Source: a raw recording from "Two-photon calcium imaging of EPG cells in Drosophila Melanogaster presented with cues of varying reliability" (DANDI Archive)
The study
The authors image EPG (head-direction) neurons in head-fixed Drosophila walking on an air-supported ball, with a visual stripe and/or wind as direction cues, to ask how cue reliability shapes the head-direction signal and how cues are combined and learned.

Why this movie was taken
One of many recordings; this block has a bright stripe as the only cue, in closed loop (it moves with the fly's own turns), before a block pairing stripe and wind. Adult female, 60D05/GCaMP7f; brightness reports calcium, a proxy for activity. The protocerebral bridge, a row of glomeruli, runs across the frame. Top: fluorescence, mean of 12 planes. Bottom: same view, rise above each pixel's 20th percentile, more smoothed; leftover brain movement also shows there. 183 frames over 59.49 s (about 0.33 s each, 3 volumes averaged). In-plane motion corrected; depth is lost; fixed contrast; scale not recorded; view may be rotated or mirrored. Chosen as the most-turning of three random stretches. Cumulative heading (degrees): 0 at 0 s, -87 at 9 s, -235 at 15 s, -209 at 18 s, -344 at 27 s, -365 at 36 s, -342 at 39 s, -433 at 42 s, -440 at 58.5 s.

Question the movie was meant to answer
How is EPG activity distributed along the bridge, and does it change as the fly turns or stays still?

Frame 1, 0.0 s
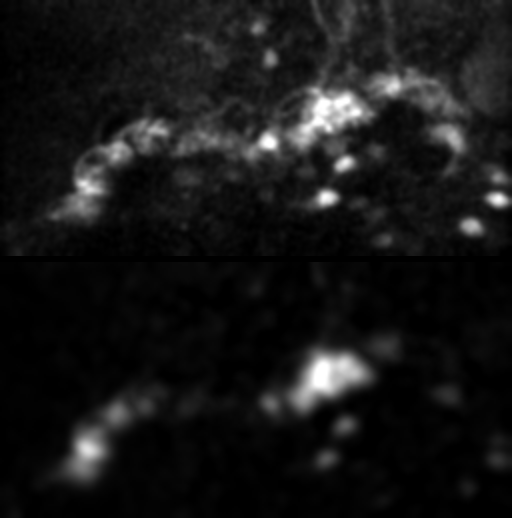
EPG neurons form the fly's internal compass. Each receives input in one sector of the ring-shaped ellipsoid body (not shown here) and sends an axon to one glomerulus of the protocerebral bridge. From other work, recurrent excitation and broad inhibition keep one bump of activity on the ring. Angular-velocity inputs shift it as the fly turns, while visual ring neurons anchor it to landmarks. Because the ring projects to both halves of the bridge, a single heading should appear as two bumps, which move the same way along the row and wrap around at its ends. This recording tests whether they do so when the stripe is the only cue, through turns and near-stillness.

At the start, the compass already holds a localised state. GCaMP7f reports strong calcium in the inner glomeruli of one half and a weaker peak near the outer end of the other, with the glomeruli between them close to baseline. Inner on one side paired with outer on the other is what two copies of one heading predict. The bright round bodies beside the bridge are probably EPG somata. Two beneath the stronger bump are also above baseline, so they may belong to active cells. A single frame cannot show which heading this pattern encodes.

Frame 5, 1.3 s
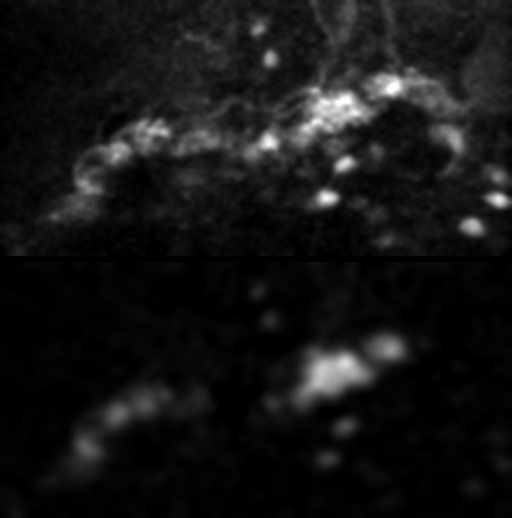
The compass has begun to move, with both copies of the bump shifting the same way along the bridge. In the half with the weaker bump, EPG calcium falls steadily at the outer end, while glomeruli nearer the midline hold their level or gain a little. In the other half, the glomerulus nearest the midline fades and the one just beyond the strong peak brightens frame by frame. One bump therefore heads toward the midline and the other away from it, as expected if a single bump is rotating around the ellipsoid body. A loss of focus would not dim one flank and brighten the other in both halves.

The shift is partial, about 30 degrees or two thirds of a glomerulus, and the strong peak has mostly dimmed in place. It matches the fly's own turn, which reaches -35 degrees at 1.5 s. Angular-velocity input is probably exciting the leading neighbours while inhibition silences the trailing cells. GCaMP7f decays slowly, so the trailing cells may have quietened sooner than their signal suggests.

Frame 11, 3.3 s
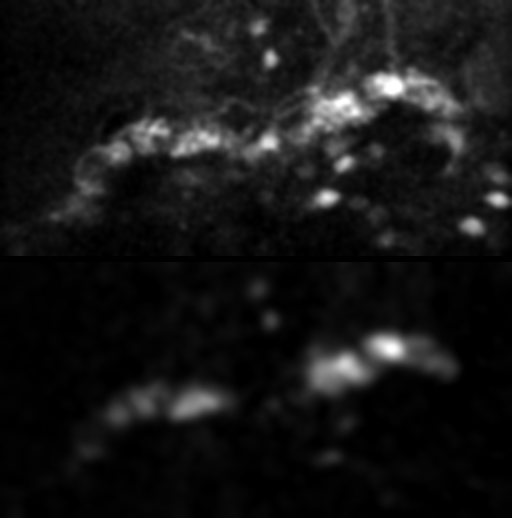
The compass bump has now advanced by roughly one and a half glomeruli since the start, and both copies made the step together. In the stronger half, EPG calcium falls in the inner glomeruli while the next one outward becomes the new peak, and the glomeruli beyond it start to rise. In the other half, the outer end fades further and a glomerulus closer to the midline climbs from near baseline to become that half's strongest. The handover is gradual at first and steepest after about 2.6 s.

Neighbouring glomeruli in one half differ by roughly 45 degrees, so this shift of about 75 degrees fits the 64 degrees the fly has turned by 3 s. Shifter neurons (PEN), driven by turning, probably push the bump, with the moving stripe supporting the same update.

The two somata beneath the bridge dim as the two above it brighten slightly, suggesting they belong to EPGs leaving and joining the bump, respectively.

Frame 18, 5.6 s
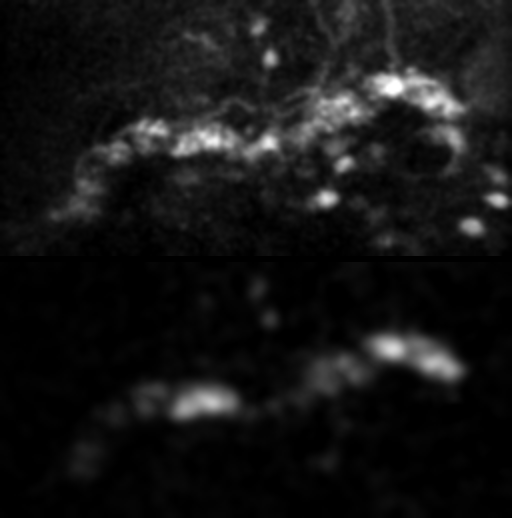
The compass bump keeps rotating in the same direction, moving about one more glomerulus in 2.3 s. In the stronger half, the inner glomeruli lose calcium steadily. The peak glomerulus dims only slightly, while its outer neighbour climbs to nearly the same level. In the other half, activity strengthens and spreads toward the midline as the glomeruli on its outer side fade. Both copies are now about equally strong.

The fly, however, has almost stopped turning: its heading goes only from -64 degrees at 3 s to -79 at 6 s. The bump therefore moves about 40 degrees while the heading changes by little more than 10. Slow GCaMP7f decay and frame averaging would make the signal trail the end of the turn, and the conversion from bridge position to angle is approximate, but the compass may also be overshooting or settling onto the stripe.

Two neighbouring glomeruli sharing the peak probably means the encoded heading lies between their preferred directions. Loss of the trailing activity sharpens the bump, probably through broad inhibition plus calcium decay. One soma beneath the bridge brightens briefly around 4 to 4.6 s while the inner glomeruli fade, so my earlier matching of somata to bump position is less secure; brain movement in depth could also explain that flicker.

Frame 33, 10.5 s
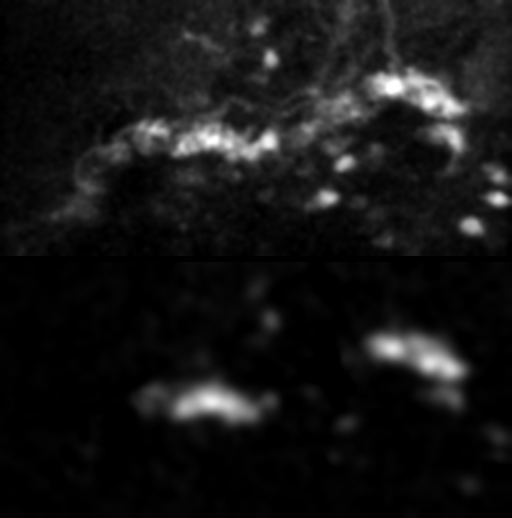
The compass bump advances, slips back, then advances again, ending about one glomerulus further along. It gains roughly half a glomerulus by 6.5 s as EPG calcium drains from the inner glomeruli. By 7.8 s both copies have slipped back by slightly less: in the half nearest the earlier strong peak, calcium returns to the inner glomeruli and falls toward the outer end, while in the other half it withdraws from the midline. Because the two copies retreat together, a brief backward step of the compass is more likely than local noise. The fly itself shows no matching reversal, its heading easing from -79 to -87 degrees between 6 and 9 s, so the slip is probably a correction of the earlier overshoot, perhaps by the stripe.

From about 9 s the advance resumes. The inner glomeruli fade to near baseline, a glomerulus at the outer end begins to rise, and the other copy spreads to the midline. The silent gap between copies is now clean, probably because inhibition and GCaMP7f decay have cleared the trailing activity.

This renewed movement fits the turn that starts at about 9 s and reaches -115 degrees by 10.5 s. The total shift since the start is about three and a half glomeruli, some 150 to 160 degrees, somewhat more than the fly has turned.

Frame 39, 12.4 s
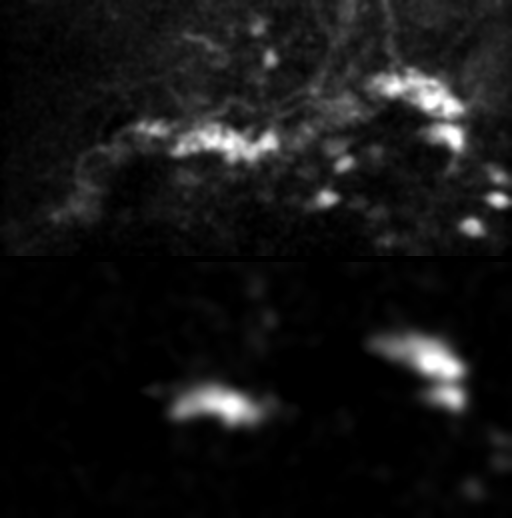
The compass bump makes another step in the same direction, slow until about 11.8 s and then faster, ending roughly half to one glomerulus further on. In the half where the bump moves outward, EPGs of the former peak glomerulus lose calcium while the next glomerulus outward takes over as the peak. The outermost visible glomerulus, barely active before, climbs sharply in the last two-thirds of a second. In the other half, the outer flank falls to near baseline and the peak shifts toward the midline.

The heading record places a turn from -87 to -235 degrees between 9 and 15 s, so this acceleration probably reflects a turn under way, with PEN input exciting the leading EPGs and inhibition silencing those behind. The leading peaks also brighten. In other recordings EPG activity can increase with turning speed, but pooling of activity into fewer glomeruli would look similar.

The outward-moving copy is now near the end of the row, so further turning in this direction should make it wrap.

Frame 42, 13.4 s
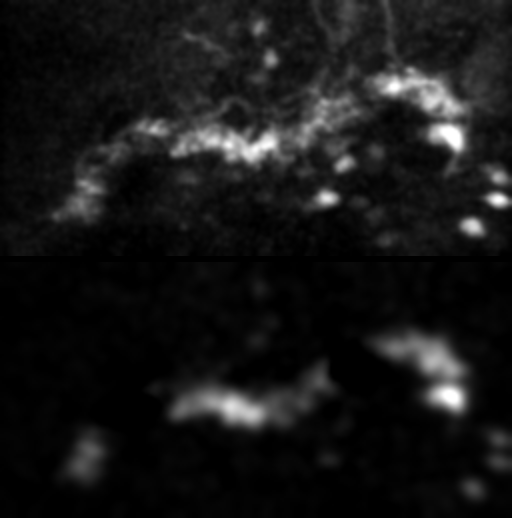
The compass bump jumps forward after a brief hold, and both copies begin to wrap around the bridge as predicted. Until 13.1 s the EPG peaks barely move. Then, within one frame, the outermost glomerulus of the half with the outward-moving bump becomes the brightest in the bridge while its inner neighbours dim. In the other half the peak edges further toward the midline. New calcium appears at that half's far outer end and in the previously silent glomeruli around the midline.

This is what a single ring bump crossing the bridge's seam should produce: each copy leaves one end of its half and re-enters at the other. Movement in depth could change brightness, but would not easily produce this matched pattern.

The step probably marks a fast phase of the turn to -235 degrees, with PEN input recruiting the leading EPGs. The old peaks remain visible, probably because GCaMP7f decays slowly and three volumes are averaged, so the true bump is likely narrower than it appears.

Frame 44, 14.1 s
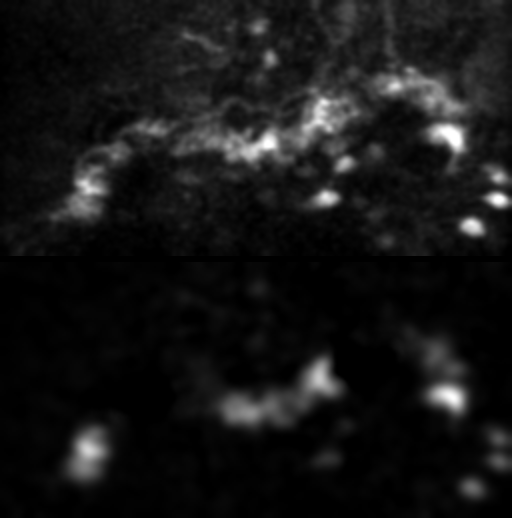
The compass bump completes most of its crossing of the bridge's seam, as activity is handed over to the re-entry sites within about two thirds of a second. EPG calcium rises steadily at the far outer end of one half, while the inner glomeruli of the other half, just past the midline, become the strongest of the central group. The trailing EPGs fade at both sites: the old inward-moving peak loses its outer flank and then dims, and the glomeruli behind the brightest outermost one fall towards baseline.

That outermost glomerulus stays bright, so the bump probably straddles the seam, where inner and outer glomeruli represent neighbouring headings. The matched rise and fall favours rotation of one bump over the appearance of a second, with broad inhibition probably silencing the cells behind. The fading supports the idea that slow GCaMP7f decay had widened the pattern.

The bump covers about 50 degrees here, some 80 degrees per second, whereas the fly turns at only about 25 degrees per second between 13.5 and 15 s. The compass therefore runs ahead of the heading by roughly one glomerulus or more.

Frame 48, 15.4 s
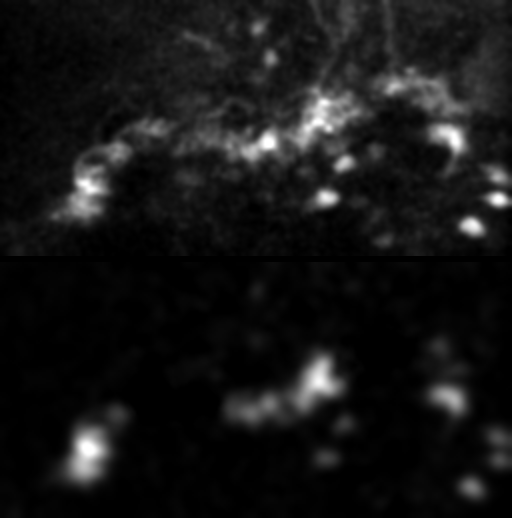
The compass bump has slowed sharply and settles into its new position, with EPG activity being redistributed around nearly fixed peaks. In both halves the re-entry sites gain calcium: the far outer glomeruli of one half and the inner glomeruli just past the midline in the other both brighten. Trailing activity drains away more gradually, from the glomeruli on the other side of the midline and from those behind the outermost one. That outermost glomerulus holds its level until about 15 s, then dims.

The slowdown suits a turn that ends near -235 degrees at 15 s. With PEN drive weaker, recurrent excitation probably strengthens the new bump while inhibition clears the old side; slow GCaMP7f decay would prolong that clearing.

Since the start the bump has moved about 300 degrees along the bridge, against 235 for the fly, so it is still ahead by more than one glomerulus. Uneven glomerulus size makes this conversion approximate.

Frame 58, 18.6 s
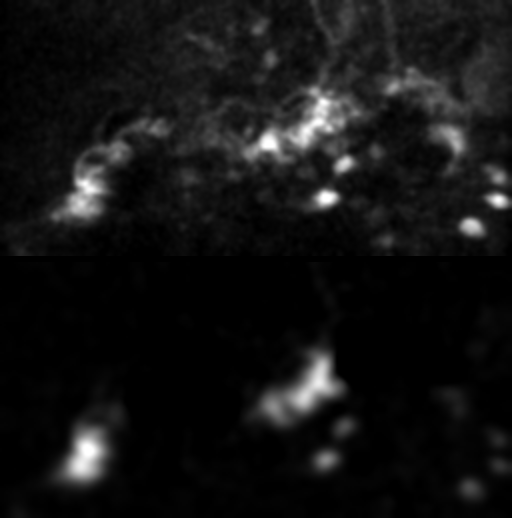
The compass bump is now consolidating rather than travelling, and both copies keep their places as trailing activity is cleared. EPG calcium in the outermost glomerulus on the old side of the seam holds until about 16.3 s, then falls almost to baseline by 18.6 s. The far end of the trailing flank across the midline fades over the same period, leaving one compact group around the midline and one at the opposite outer end.

The fly meanwhile turns back from -231 degrees at 16.5 s to -209 at 18 s. Within each copy, weight shifts slightly that way: glomeruli nearest the midline gain, and the outer copy loses its inner flank. The average position of the bump does not move backward, however, so this may be sharpening, and the compass is now about two glomeruli ahead of the heading.

The late, seconds-long fade is too slow for GCaMP7f decay alone, since EPGs behind the bump lost half their signal in about half a second during the crossing. The outermost EPGs therefore probably stayed active, either as the trailing flank of a broad bump that spans the seam or until recurrent competition and inhibition settled it on one side. The somata beneath the bridge brighten again as the inner glomeruli beside the midline do, partly restoring my earlier soma match.

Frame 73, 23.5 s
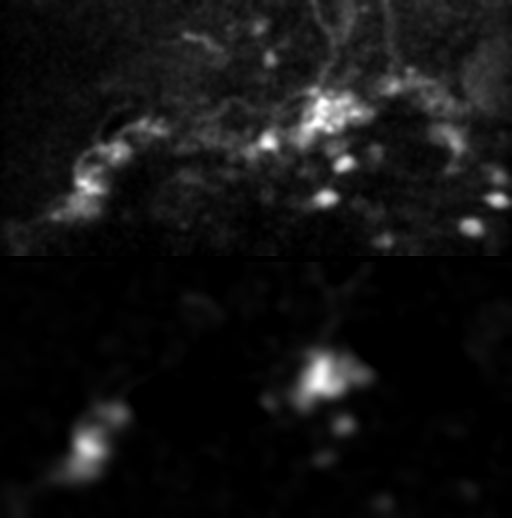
The compass bump leaves its resting place and drifts again in its original direction, by nearly one glomerulus in each copy. EPG calcium first drains from the trailing flank across the midline, mostly by 20.9 s. The leading shoulder appears faintly then, hesitates, and becomes clear only from 22.9 s, as the next glomerulus outward joins. In the other half, the outermost glomerulus dims while its inner neighbour brightens from about 20.9 s. This matched shift favours rotation over mere sharpening.

The fly is well into its next turn, from -213 degrees at 19.5 s to -271 at 22.5 s. The bump covers only about 35 degrees, less than half as much, so its lead over the heading shrinks. Turning input and a stripe-driven correction may be pulling in opposite directions here, but the movie cannot separate them. EPGs near the midline stay the peak, so activity is mainly exchanged at the bump's flanks.

The lower soma beneath the bridge dims with the trailing flank while the upper holds. They therefore probably belong to EPGs with different preferred headings, which refines my earlier pairing of the two.

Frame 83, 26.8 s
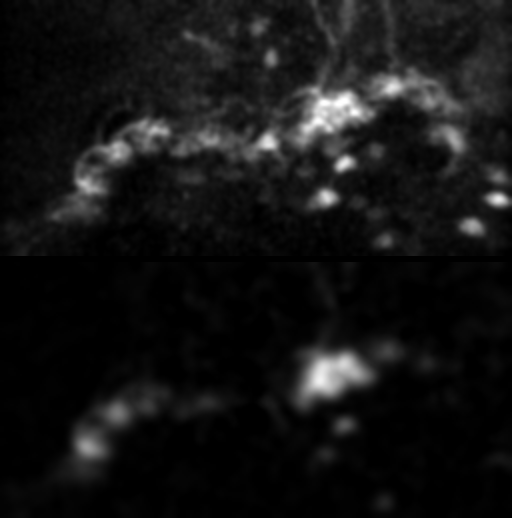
The compass bump keeps moving in its original direction, but it advances by widening its leading side more than by moving its peak. In the copy near the midline, the outward shoulder strengthens by 24.5 s while the old peak EPGs hold. In the other copy, the outermost glomerulus fades and the peak dims slightly. From 25.8 s, faint calcium appears in several glomeruli ahead of both copies, reaching well toward the midline in the outer copy. The turn is nearly over by then, with heading at -336 degrees at 25.5 s and -344 at 27 s, so turning drive is not an obvious cause. Looser inhibition around a weakening bump could also explain it, and some depth movement could exaggerate it.

Heading changes by 135 degrees between 18 and 27 s, about three glomeruli, yet the bump has moved only about 75 degrees, less than two. It therefore lags here, after running ahead in the earlier turn. Its pattern is now close to the starting one, which suits the nearly full circle turned, so the earlier excess was probably temporary.

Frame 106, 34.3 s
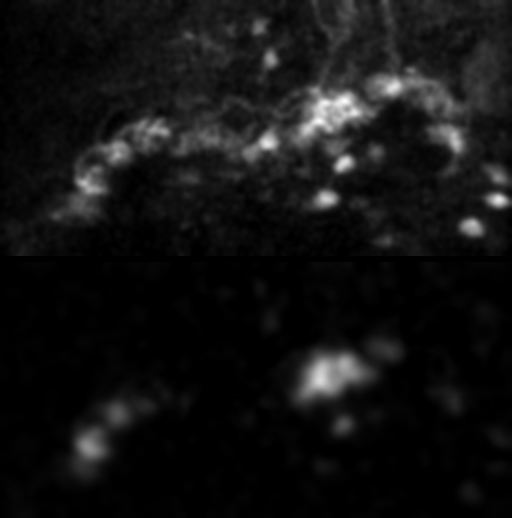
The compass bump holds its place, and its surroundings fill with weak activity and are then cleared without either peak moving. The fly hardly turns at first, staying between -344 and -346 degrees from 27 to 31.5 s. Over those seconds weak EPG calcium spreads through most of the glomeruli between the copies and along the outer part of the half with the stronger bump. It is strongest around 29.4 to 30.7 s, when that bump dims by about a quarter. Some spread remains until about 32.7 s, and by 33.3 s the gaps are nearly silent.

Inhibition had probably loosened temporarily, and recurrent excitation then restored one compact state, with the stripe helping to hold it. The recovery coincides with a small turn, from -346 degrees at 31.5 s to -364 at 33 s. From other work, EPG bump amplitude rises with turning speed, partly through dopamine (PMC9729112), so low turning or arousal may have weakened the bump, though walking is not shown. Depth movement may contribute: the soma under the bump almost vanishes at 33 s just as the bump looks brightest, so that peak is not secure evidence of stronger firing.

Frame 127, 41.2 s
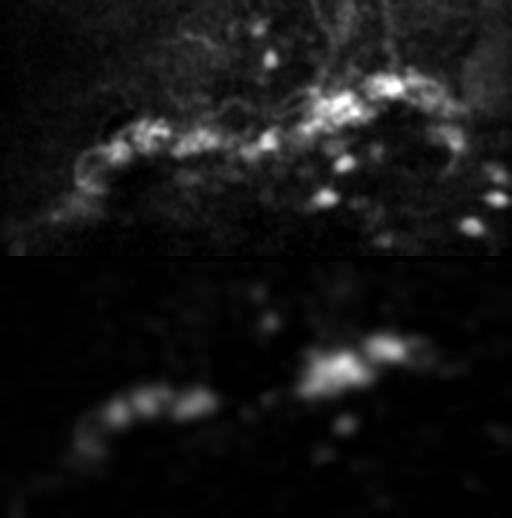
The compass bump first edges backward, then advances quickly in its original direction. Up to 36.6 s the leading shoulder of the copy near the midline fades. By 37.9 to 38.9 s EPG calcium has grown on that copy's midline side and at the far outer end of the other copy. This matched reversal of some 15 to 20 degrees fits the small return from -365 to -342 degrees, so the compass follows even a slight turn back.

Between 39.9 and 41.2 s, the next glomerulus outward brightens strongly beside the midline copy, whose peak EPGs dim only partly. The other copy's outer end collapses as activity spreads over three glomeruli toward the midline. A turn to -433 degrees occurs between 39 and 42 s, so PEN input is probably recruiting leading EPGs faster than the trailing ones fall silent. Calcium decay and frame averaging would widen this moving bump, so its unequal-looking advance in the two halves need not mean the copies have decoupled.

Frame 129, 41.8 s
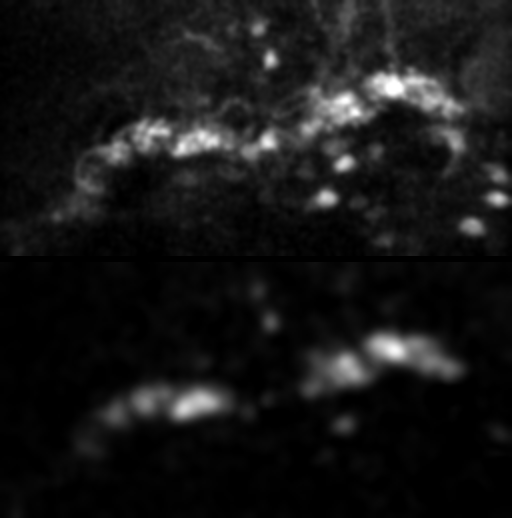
The compass bump completes its handover in the same direction, and both copies now show the advance clearly. In the copy beside the midline, EPG calcium drops in the old peak glomeruli, mostly by 41.5 s, while the next glomerulus outward becomes the brightest and those beyond it climb from near baseline over both frames. In the other half, activity spread over three glomeruli gathers into the one nearest the midline, which brightens steadily as the outer ones fade. This supports my view that the unequal advance seen just before was a transition, not decoupling.

The timing fits the turn from -342 degrees at 39 s to -433 at 42 s. PEN input is probably still pushing the leading EPGs, while inhibition silences those behind; GCaMP7f decay probably leaves the residual trailing signal. The lower soma beneath the bridge is already close to baseline while the upper persists, agreeing with their having different preferred headings.

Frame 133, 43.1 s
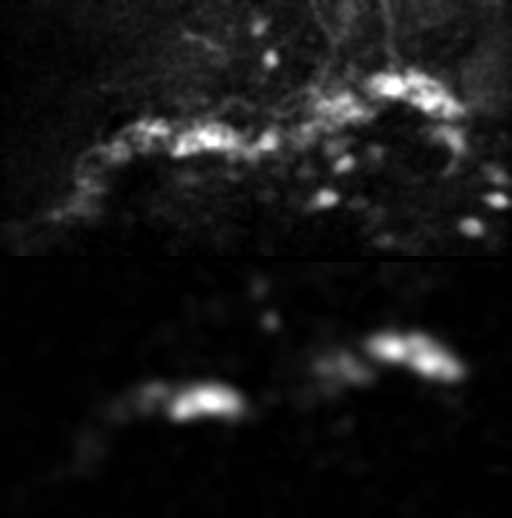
The compass bump is settling further along: it advances by nearly one more glomerulus while both copies shed their trailing side and become compact. In the half where it moves outward, EPG calcium keeps draining from the old peak glomeruli beside the midline. The next glomerulus outward holds, and its outer neighbour climbs to nearly match it by 43.1 s. In the other half, the outer glomeruli fade, mostly by 42.5 s, as the peak strengthens and extends toward the midline.

Heading is already -433 degrees at 42 s and -429 at 43.5 s, so the bump finishes its move about a second after the fly stops. Slow calcium decay and inhibition of the trailing EPGs could produce this lag. The shift since 39 s is about 120 degrees, between two and three glomeruli, rather more than the 90 or so turned. The pattern closely matches the one the bridge held at 6 to 9 s, when the fly last faced this way after turning about -80 degrees, so the compass keeps roughly the same relation to the stripe.

The upper soma beneath the bridge drops abruptly at 42.5 s and recovers only partly by 43.1 s. Depth movement probably explains the sudden loss, and departure from the bump the lower level afterwards.

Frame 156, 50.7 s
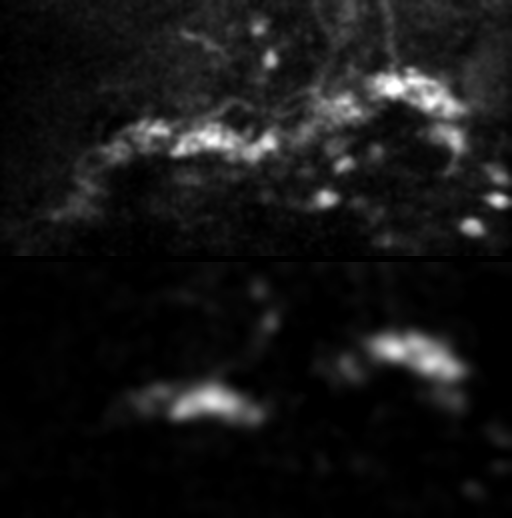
The compass bump now nearly holds its place. It gains about half a glomerulus more by 45.8 s, then both EPG peaks stay on the same glomeruli, varying by only some 10 degrees either way. The fly is not quite still: its heading returns from -441 degrees at 45 s to -413 at 48 to 49.5 s. Recurrent excitation probably sustains the bump, with the slowly moving stripe helping to pin it.

The flanks still adjust. Calcium in the trailing inner glomeruli beside the midline falls almost to baseline by 45.8 s. That clearing took seconds, so it probably reflects falling EPG activity as well as GCaMP7f decay. From 48 s, weak activity extends the leading side of both copies, toward the midline in one half and to the next outer glomerulus in the other. At 49 to 50.3 s the trailing inner glomeruli also return faintly while the leading extension shrinks. That brief lean backward suits the fly's small turn back, but it is well under one glomerulus.

Both peaks dim slightly by 50.7 s. Somata at the edge also change then, so depth movement could contribute, and weaker firing is not established.

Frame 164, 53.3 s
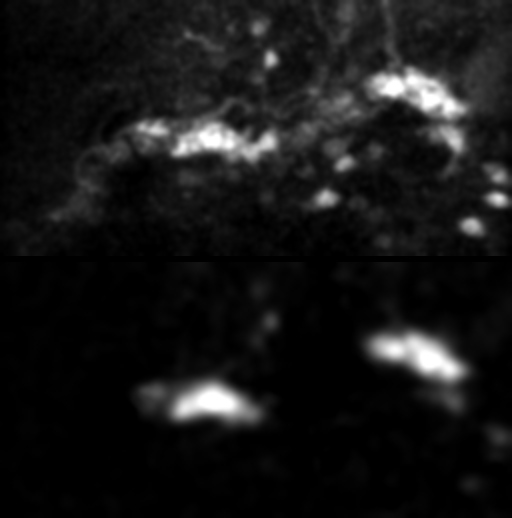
The compass bump sharpens with little movement, as EPG activity concentrates in the same peak glomeruli of both copies. Beside the midline, the faint calcium in the trailing inner glomeruli falls mostly by 51.0 s, flickers weakly, and is gone by 53.3 s. The trailing outer flank of the other copy narrows and fades too. Over the same period both peaks gradually brighten, clearly by 53.3 s, reversing the slight dimming seen before.

The loss of trailing activity moves the bump's centre forward by about 10 to 15 degrees. The fly turns the same way, from -413 degrees at 49.5 s to -433 at 51 s and -437 at 52.5 s, so a small rotation and a sharpening probably occur together. Brighter peaks and darker flanks suit recurrent excitation strengthening the occupied heading while broad inhibition suppresses its neighbours. A uniform gain in brightness would not dim the flanks, although movement in depth could still exaggerate the peaks. Renewed turning, arousal or walking might also raise bump strength, but walking is not shown.

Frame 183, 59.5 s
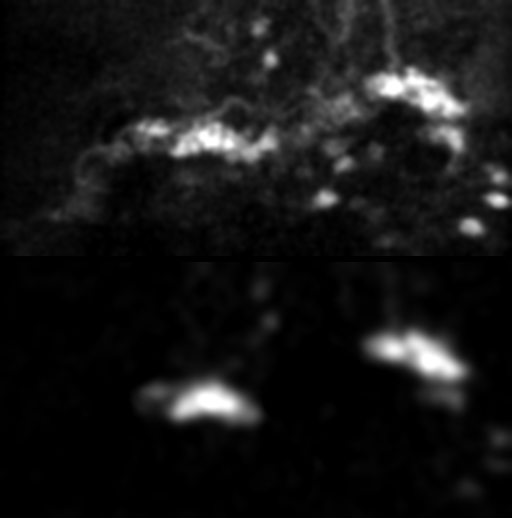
The compass bump holds the same heading to the end, with no visible step in either copy. EPG calcium stays on the same glomeruli in both halves, and the gap between them remains near baseline. The sharpening seen by 53.3 s is kept: both peaks flicker from frame to frame but stay brighter and more compact than before 51 s. Heading stays between -437 and -446 degrees over these seconds, so the bump is strong although the fly hardly turns. Recurrent excitation probably sustains it, broad inhibition keeps its rivals quiet and the stripe steadies it, though these causes cannot be separated here. Walking straight ahead or arousal could keep it strong, but neither is shown.

Across the recording, both copies moved together during turns, wrapped once and stayed nearly put when the fly barely turned. They end about three glomeruli beyond their starting pattern after one circuit, somewhat more than 440 degrees predicts. Yet the pattern is nearly the one held at 6 to 9 s, when the fly faced the same way, and the starting pattern returned after one full turn, at 33 to 37 s. The compass therefore kept roughly the same relation to heading, apart from running well ahead near 18 s.

